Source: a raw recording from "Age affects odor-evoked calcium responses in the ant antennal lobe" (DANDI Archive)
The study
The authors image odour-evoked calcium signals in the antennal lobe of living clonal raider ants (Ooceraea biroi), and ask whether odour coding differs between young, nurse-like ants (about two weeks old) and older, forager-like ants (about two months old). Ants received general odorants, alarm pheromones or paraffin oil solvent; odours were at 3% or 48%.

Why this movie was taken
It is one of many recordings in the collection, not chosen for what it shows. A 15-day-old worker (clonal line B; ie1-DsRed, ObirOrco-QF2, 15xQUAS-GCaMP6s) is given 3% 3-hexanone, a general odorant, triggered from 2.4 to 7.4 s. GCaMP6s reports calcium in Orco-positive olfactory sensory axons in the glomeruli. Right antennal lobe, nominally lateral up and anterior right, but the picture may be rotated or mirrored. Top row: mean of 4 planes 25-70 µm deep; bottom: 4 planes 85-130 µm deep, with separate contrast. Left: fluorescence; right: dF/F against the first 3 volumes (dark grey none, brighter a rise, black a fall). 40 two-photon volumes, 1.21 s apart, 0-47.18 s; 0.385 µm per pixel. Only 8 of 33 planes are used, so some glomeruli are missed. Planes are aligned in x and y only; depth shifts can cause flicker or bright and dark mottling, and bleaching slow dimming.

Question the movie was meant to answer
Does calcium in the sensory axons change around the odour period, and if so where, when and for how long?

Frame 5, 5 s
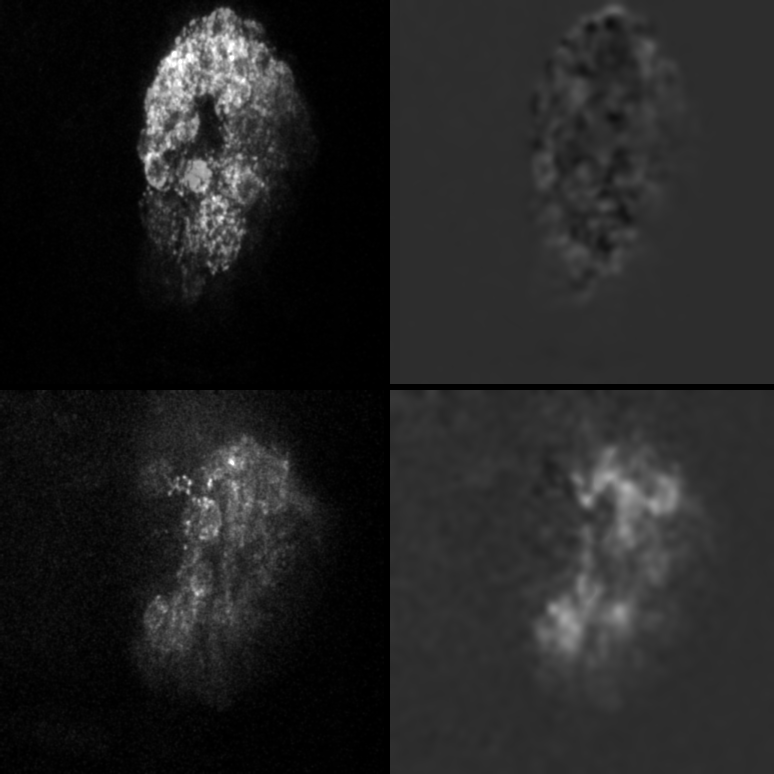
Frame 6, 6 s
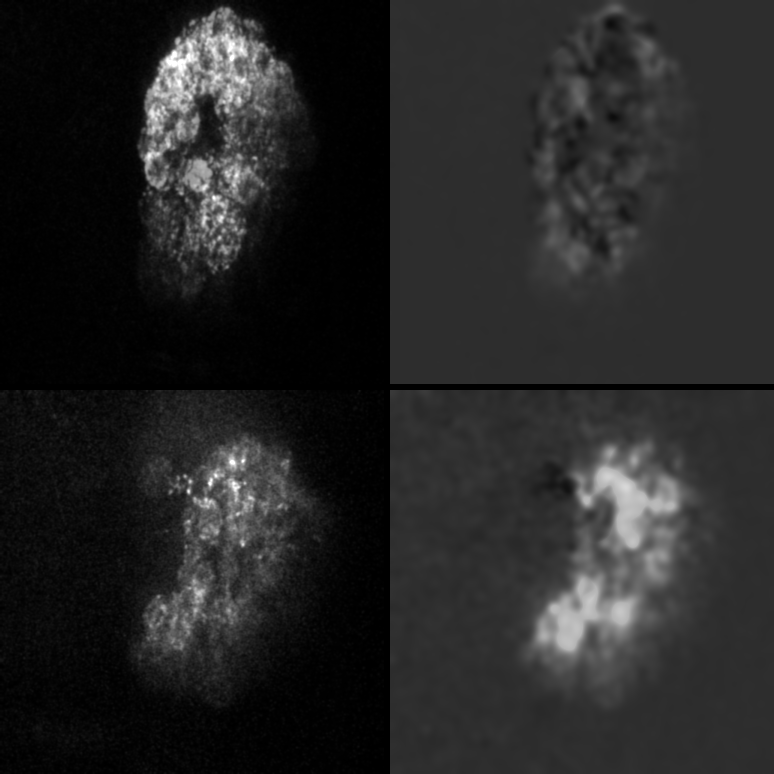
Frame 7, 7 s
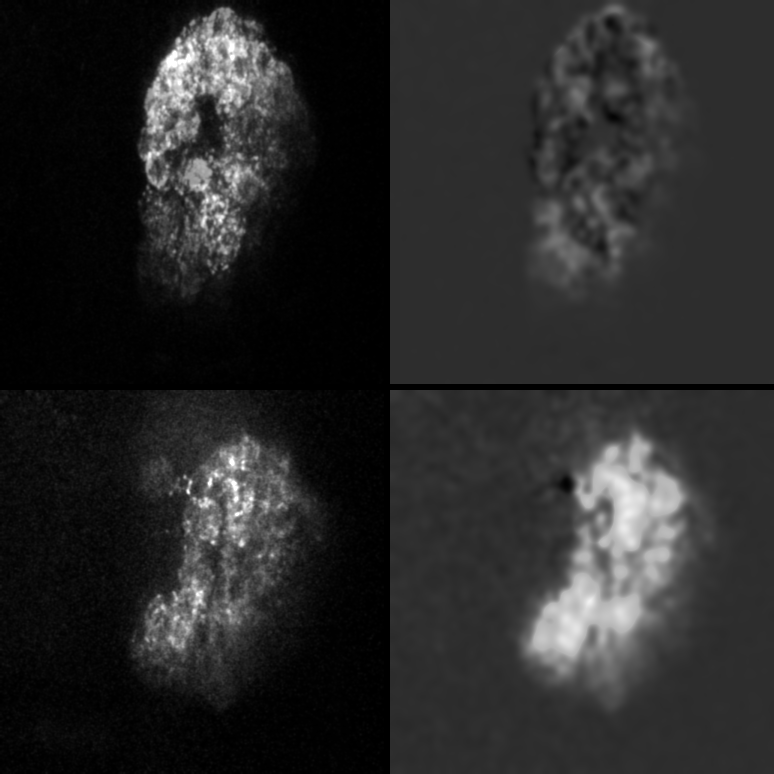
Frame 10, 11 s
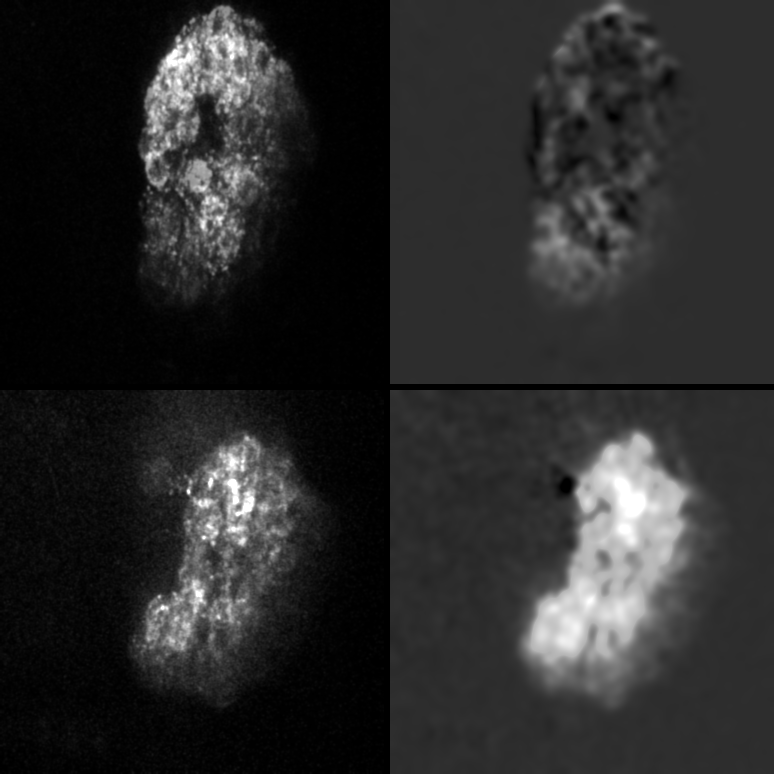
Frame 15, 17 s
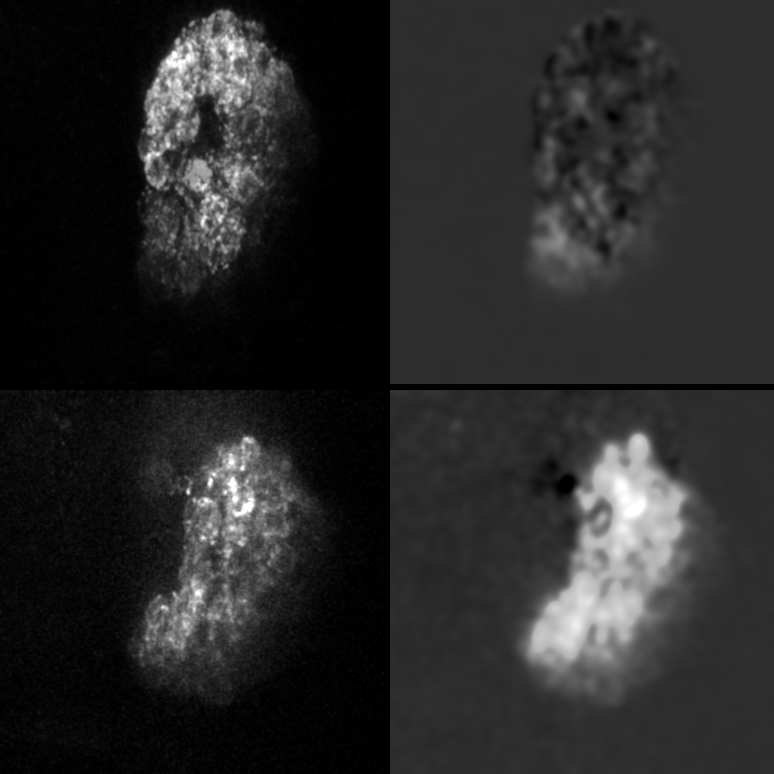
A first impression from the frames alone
Sensory terminal signal outlasts a 5 s odour by tens of seconds and clears at different rates in different places. Frames show the deep rise starting at about 5 s, peaking at 10-11 s, holding nearly flat to about 18 s, then falling unevenly. The middle band and the far region thin and break up, while a compact strip at the main peak is still bright at 47 s. The notes cite fly work in which most sensory axons return to baseline within about 20 s, and GCaMP6s decay alone is too fast to explain this. Lingering 3-hexanone, continued firing after the odour or slow presynaptic calcium removal are inferred causes. Vapour alone should scale all terminals of one receptor type together, so regional differences could reflect receptor sensitivity. The notes say a repeat trial recovers by about 40 s, so the last part here is probably partly displacement.

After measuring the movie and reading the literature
Ant smell-nerve signal outlasts a brief odour
After a 5-second puff of 3-hexanone, the calcium signal in ants' smell-nerve endings stayed above half its peak for about 10 to 27 seconds in four of four recordings from three ants, and the uneven fading seen in one recording did not reappear when that ant smelled the odour again.

Two needed tests could not be run: vapour at the antenna and depth-corrected registration. The cause of the tail is therefore untested.

What is seen is a calcium signal that outlasts the odour. In the deep planes it rises from about 4.8 s, peaks at 10.9 s (dF/F 1.37), is last above half peak at 29 s and keeps 29% at 47 s. Display clipping and repeated frames are excluded. The same ant's propionic acid trial shows -0.08 late against +0.49 here, so drift or bleaching does not make it. The signal stays above half peak beyond the trigger's end in 4 of 4 3-hexanone movies from 3 young ants, but for about 10 to 27 s. A clear signal at 47 s occurs in only 2 of 4. Odour reaches the antenna late, so these figures probably overstate the true lag (inference).

The fall is uneven within this trial, and reliably so: odd and even frames agree at 0.93-0.96. But the reader's places are wrong: the long-lived strip keeps the same share of its own peak (0.33) as the opposite end (0.32), and the middle band keeps more (0.46). It looks persistent because it began bright.

Nor does the uneven pattern return in that ant's second trial. The peak map does (rho 0.71) while late retention does not (0.03), and no tested alignment raises it above 0.20. A shared pattern of the observed size, added by computer, gives about 0.39. This is one pair of trials. Against my reading, there is a weak match at 17-19 s (0.33), and ant C shows large differences between places. My first argument, that a single time course carries nearly all the power, fails: widely differing decay times would look almost the same. Averaging planes 15 um apart mixes glomeruli and could hide real local differences; depth shift could create false ones. Glomerulus-specific decay therefore keeps a probability of 0.25.

Lingering vapour, continued firing and slow terminal calcium handling all remain open. The propionic acid trial gave no rise with which to judge washout.

The source paper's Fig 4 caption indicates 3-hexanone time courses at 48%, and its text reports slower decline in one glomerulus of old ants. The nearest other paper opened, in flies, already reports prolonged sensory-axon responses whose post-odour patterns do not reproduce between trials. What is left is an ant example with a longer tail over most of the responding area, cause unknown.

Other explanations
WHERE IT DIFFERS
1. Glomerulus-specific decay (receptor sensitivity or calcium removal): 0.25. For: within-trial stability 0.93-0.96, weak repeat at 17-19 s, ant C's spread, and the averaging can hide single glomeruli. Against: late map does not repeat; early rise does not predict retention (rho -0.16, -0.15 at 16 px; -0.21, -0.08 at 24 px).
2. Motion, focus or bleaching makes the whole tail: 0.05. Against: propionic acid trial -0.08, smooth fall, seen in 4 of 4 3-hexanone movies.
WHY IT LASTS (untested; shares sum to 1)
3. Lingering vapour in rig or antenna: 0.5. For: delayed onset; no vapour trace found. Against: last-half-peak times of 16.9-33.9 s for one nominal odour and rig, and 29.0 against 21.8 s in one ant. The propionic acid trial cannot test washout since it gave no rise.
4. Continued firing or slow terminal calcium, including stores: 0.45. For: PMC3226658 in flies. Against: nothing here isolates it.
5. Sensor decay alone: 0.05; GCaMP6s falls within seconds (established knowledge), though saturation may stretch the plateau.

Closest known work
Nearest: PMC5960692 (opened): fly sensory axon calcium. Same: a median 27% of ORN responses were prolonged, and post-odour ORN patterns were stable within a trial but not odour-specific or reproducible between trials. Differs: 10 s odours, PID-checked pulses, most positive responses at baseline within the 20 s recording, post-odour pattern unlike the odour pattern. Left as new: an ant case, longer tail, covering most of the deep responding area.
PMC11265976 (opened): the source. Same: 3-hexanone time courses, one glomerulus with age-dependent decline. Differs: 48%, six chosen glomeruli.
PMC3226658 (opened): fly ORN terminals, 5 s odour. Same: store-dependent component that lengthens responses. Differs: bioluminescent reporter, adaptation focus.
PMC6581506 (opened): fly ORN terminal calcium stays sustained while firing adapts. Differs: sustained stimuli, not a tail.
PMC10334690 (tried, not in the open collection): from memory the earlier ant paper; not checked.

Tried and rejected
Single-component (SVD) power as proof of one rate: rejected; after the peak it is 0.98 main, 0.96 repeat, 0.93 ant C, 0.88 ant B, and simulated 10-60 s decays give 0.974-0.978. Lateral drift as cause of the tail and display clipping: rejected. Early-rising places last longest: not found. Fractional retention rising with peak (rho 0.25-0.77): goes with negative offsets of -0.08 and -0.19, as bleaching or displacement would give. Per-block tau (10-90%: 9.7-40.2 s main, 13.7-22.5 repeat, 10.1-60.5 ant C, 6.0-16.6 ant B): poorly constrained with a free offset. Trial order unknown in the record as read, so no adaptation claim.
PROCESSING: averaging 4 planes 15 um apart, smoothing and 12-24 px blocks mix glomeruli; they can hide or blur local decay differences but cannot make a lobe-wide tail. Using 8 of 33 planes leaves other glomeruli uncounted. xy-only alignment lets depth shift create local patchiness. A 3-volume baseline affects the absolute dF/F.

